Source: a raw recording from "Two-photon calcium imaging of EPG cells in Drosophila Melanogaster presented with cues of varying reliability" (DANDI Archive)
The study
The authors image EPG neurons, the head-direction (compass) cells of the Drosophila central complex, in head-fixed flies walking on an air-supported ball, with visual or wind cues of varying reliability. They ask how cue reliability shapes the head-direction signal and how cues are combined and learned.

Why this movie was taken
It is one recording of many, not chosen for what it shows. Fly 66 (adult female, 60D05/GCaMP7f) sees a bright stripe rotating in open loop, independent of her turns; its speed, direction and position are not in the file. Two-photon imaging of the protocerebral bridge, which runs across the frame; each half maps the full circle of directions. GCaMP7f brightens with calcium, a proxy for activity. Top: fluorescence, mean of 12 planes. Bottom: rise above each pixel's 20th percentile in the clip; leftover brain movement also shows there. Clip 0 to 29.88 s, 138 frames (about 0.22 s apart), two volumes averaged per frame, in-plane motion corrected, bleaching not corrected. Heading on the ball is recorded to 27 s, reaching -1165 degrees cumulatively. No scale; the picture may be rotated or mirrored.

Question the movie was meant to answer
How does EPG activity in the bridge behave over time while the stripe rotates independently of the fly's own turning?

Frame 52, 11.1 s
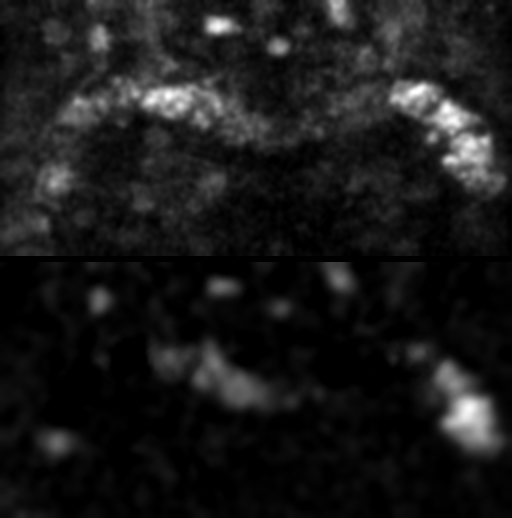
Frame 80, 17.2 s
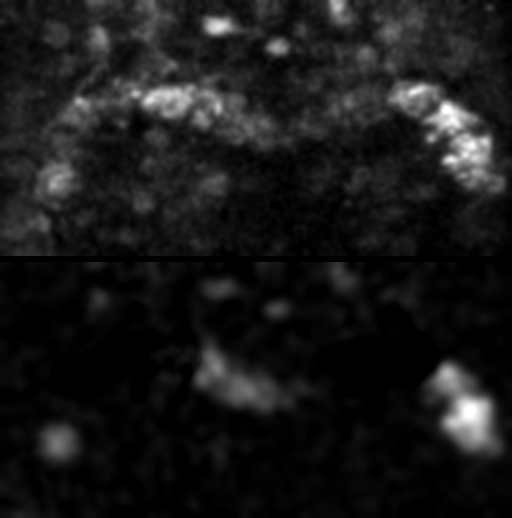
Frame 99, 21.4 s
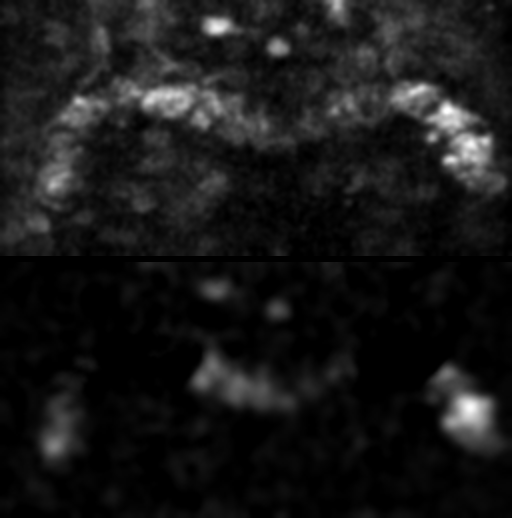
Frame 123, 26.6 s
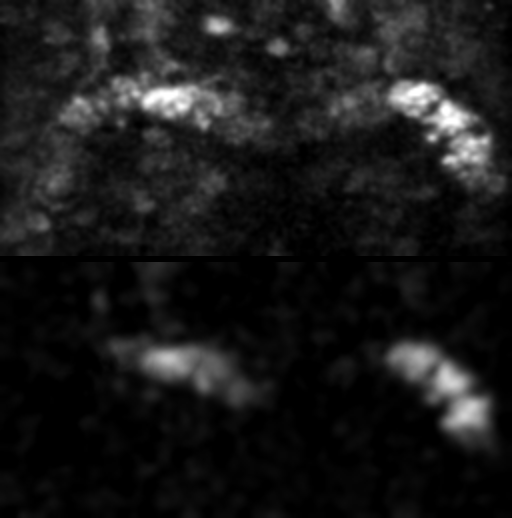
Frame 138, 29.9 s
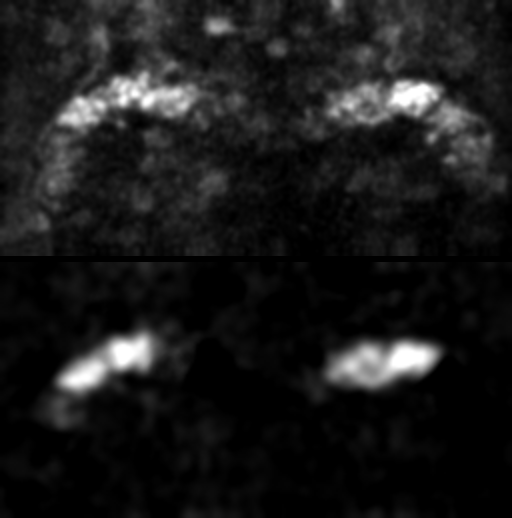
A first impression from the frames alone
Laps turning into swings look like a rotating input added to a fixed input, with weak, broad activity when the two would oppose. Seen: late pauses are mid-arm, strong and compact (22.0, 24.6, 27.3 to 28.1, 29.9 s). Late forward excursions end in dim or broad activity (25.5 to 25.7, 29.2 to 29.4 s), after which the bump re-forms mid-arm, at 29.7 s about 45 degrees behind its 27.9 s position. Inference: adding a rotating vector (stripe) to a stationary one predicts this. If the rotating input is larger the bump laps; if the fixed input is larger it advances slowly near alignment, loses amplitude near opposition and snaps back. A small change in relative weight would then turn laps into swings with no backward turn by the fly. The fixed input could be a learned bias in ring-neuron synapses, a stationary visual feature or a self-motion estimate that has stopped updating; none is identified here. Against a constant mid-arm bias, the bump is strong at the seam near 13.3 and 19.6 s.

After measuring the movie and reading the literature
Fast stripe swings the fly's compass signal
While a bright stripe circled one fly at an inferred 180 degrees per second, her compass signal stayed timed to it but late in the clip swung back in 5 of 6 cycles instead of completing the circle; a second slow input could explain the direction but not the signal's strength, and a patch of the orbit that drives the cells poorly could give similar swings.

One fly watches a stripe turn around her while her compass bump is imaged. The reader's late frames are right: the bump is strong mid-arm at 22.0, 24.6, 27.3-28.1 and 29.9 s, weak at 25.5-25.7 s, nearly absent at 29.2-29.4 s, and re-forms 41 degrees behind. Both bridge halves agree.

The decisive tests of the proposed cause came out against it or mixed. If a rotating and a fixed input simply added, amplitude should fall when they oppose: measured r=0.19, simulated sums 0.52-0.62, 0 of 500 as low. Mean returns are no faster than advances (-198 vs +203 deg/s), although the medians are (-198 vs 146). The second input is not fixed; it moves from 38-98 degrees early to 275 and then 190.

What is seen: a component locked to the stripe. The bump's spectrum peaks at +184 to +188 deg/s; four other open-loop clips peak just above 60 or 90, so this is inferred to be the 180 deg/s condition. Stripe phase predicted from 8-17 s matches the late phase within 3-19 degrees, so the stripe did not reverse. Net turn is near zero in 5 of 6 late cycles, but only 2 of the 4 cycles before were laps. A slow component grows from 0.07 to 0.20 (p=0.02, split chosen on the same data).

For bump direction a rotating plus drifting static vector fits best late: error 0.177, against 0.363 for a drifting static direction and 0.365 for an unanchored slipping attractor. But held-out halves are poor (0.465, 0.592), and at 8-17 s other models fit better.

Averaging and indicator decay matter. A simulation in which the bump merely waits out a poorly driven part of the orbit, then is low-pass filtered and frame-averaged, gives laps with the early fit and zero-turn swings with the late fit. It fits late data worse (0.252) but predicts held-out halves equally well, so it remains open. Against it, 5 of 7 late passages step backward through two or three intermediate positions.

Swing-like cycles occur in 3 of 4 other open-loop movies, but none changes from laps to swings; two change the other way. Self-motion fits poorly as the second input here (p=0.084) though heading explains slow motion in the sister trial.

The source paper reports these trials only in Extended Data Fig. 7, not viewable here. The nearest paper opened, a ring-attractor model, already predicts oscillation between a fast cue and a self-motion signal. This is a possible in vivo case of that kind, from six cycles in one fly; the cause is untested, and the logged stripe angle would settle it.

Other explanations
1. Poorly driven part of the orbit plus indicator decay and frame averaging (30%). For: a simulation in which the bump holds at the edge of a fitted undriven sector, low-pass filtered and frame-averaged, gives net turns of 1.0 per cycle with the early fit (gap 120 deg) and 0.0 with the late fit (gap 158 deg), so laps and swings can differ only in how a gap is crossed; held-out error equals the sum model. Bump-stripe coupling is poor at inferred stripe 0-90 deg; one panel is missing at the fly's right. Against: late error 0.252 vs 0.177; it needs a 0.46 s time constant near the bound late and 0.11 s early; its amplitude prediction also fails (r=-0.04).
2. Conflict with self-motion, a second input that moves (20%). For: the bump follows -heading late in the closed-loop movie; a published model oscillates between a fast cue and a shifting signal; in sister trial f66a heading at gain 0.3 lifts fit from 0.22 to 0.69 (permutation p<0.002, but gain at the scan edge). Against, main movie: best gain 1.2, p=0.084, and the slow component moves back about 85 deg at 10-27 s while turning predicts about 650 deg forward.
3. Pure attractor slip without anchor (5%): late error 0.365, but good at 8-17 s (0.227).
4. Stripe reversal, brain motion, bleaching or spliced frames (<5%): phase continuity, half-to-half agreement, no duplicates.

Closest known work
Nearest opened: PMC11365315, a ring-attractor model; with a cue moving fast relative to a self-motion signal (gain >2) the bump stops following and "oscillates between the two signals". Same: fast cue, second drive, alternating tracking. Differs: model only, second signal is moving self-motion, no imaging. What is left as new: an in vivo example in one clip, with amplitude not behaving as a sum.
PMC12321575 (source, opened): weighting of conflicting cues in EPG; no such dynamics found.
PMC5440168 (passages opened): P-EN angular velocity integration; no hit for open loop or conflict.
PMC3866453 (abstract only): cue averaging in rodent head-direction cells depends on disparity.
PMC13450861, PMC9286743 (abstracts only): ring-attractor models. Search was limited to open PMC and ten queries.

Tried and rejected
PCA/EM phase map collapsed to two states; replaced by a position sinusoid. Amplitude, mean F and dF/F against stripe minus bias: none significant in the late part; |z| passes the shift-null only at 8-17 s, where the bias is small (r=0.18). Same-position amplitude on advance vs return 0.37 vs 0.30, p=0.10, suggestive only. Heading as second input, main movie: p=0.084. Unanchored slip 0.365 and anchored slip 0.231 late (coarse optimiser). Gap + indicator simulation: 0.252 late, not excluded. The earlier comparison with a driftless constant (0.50) overstated the gain; the drifting-static baseline is 0.363.

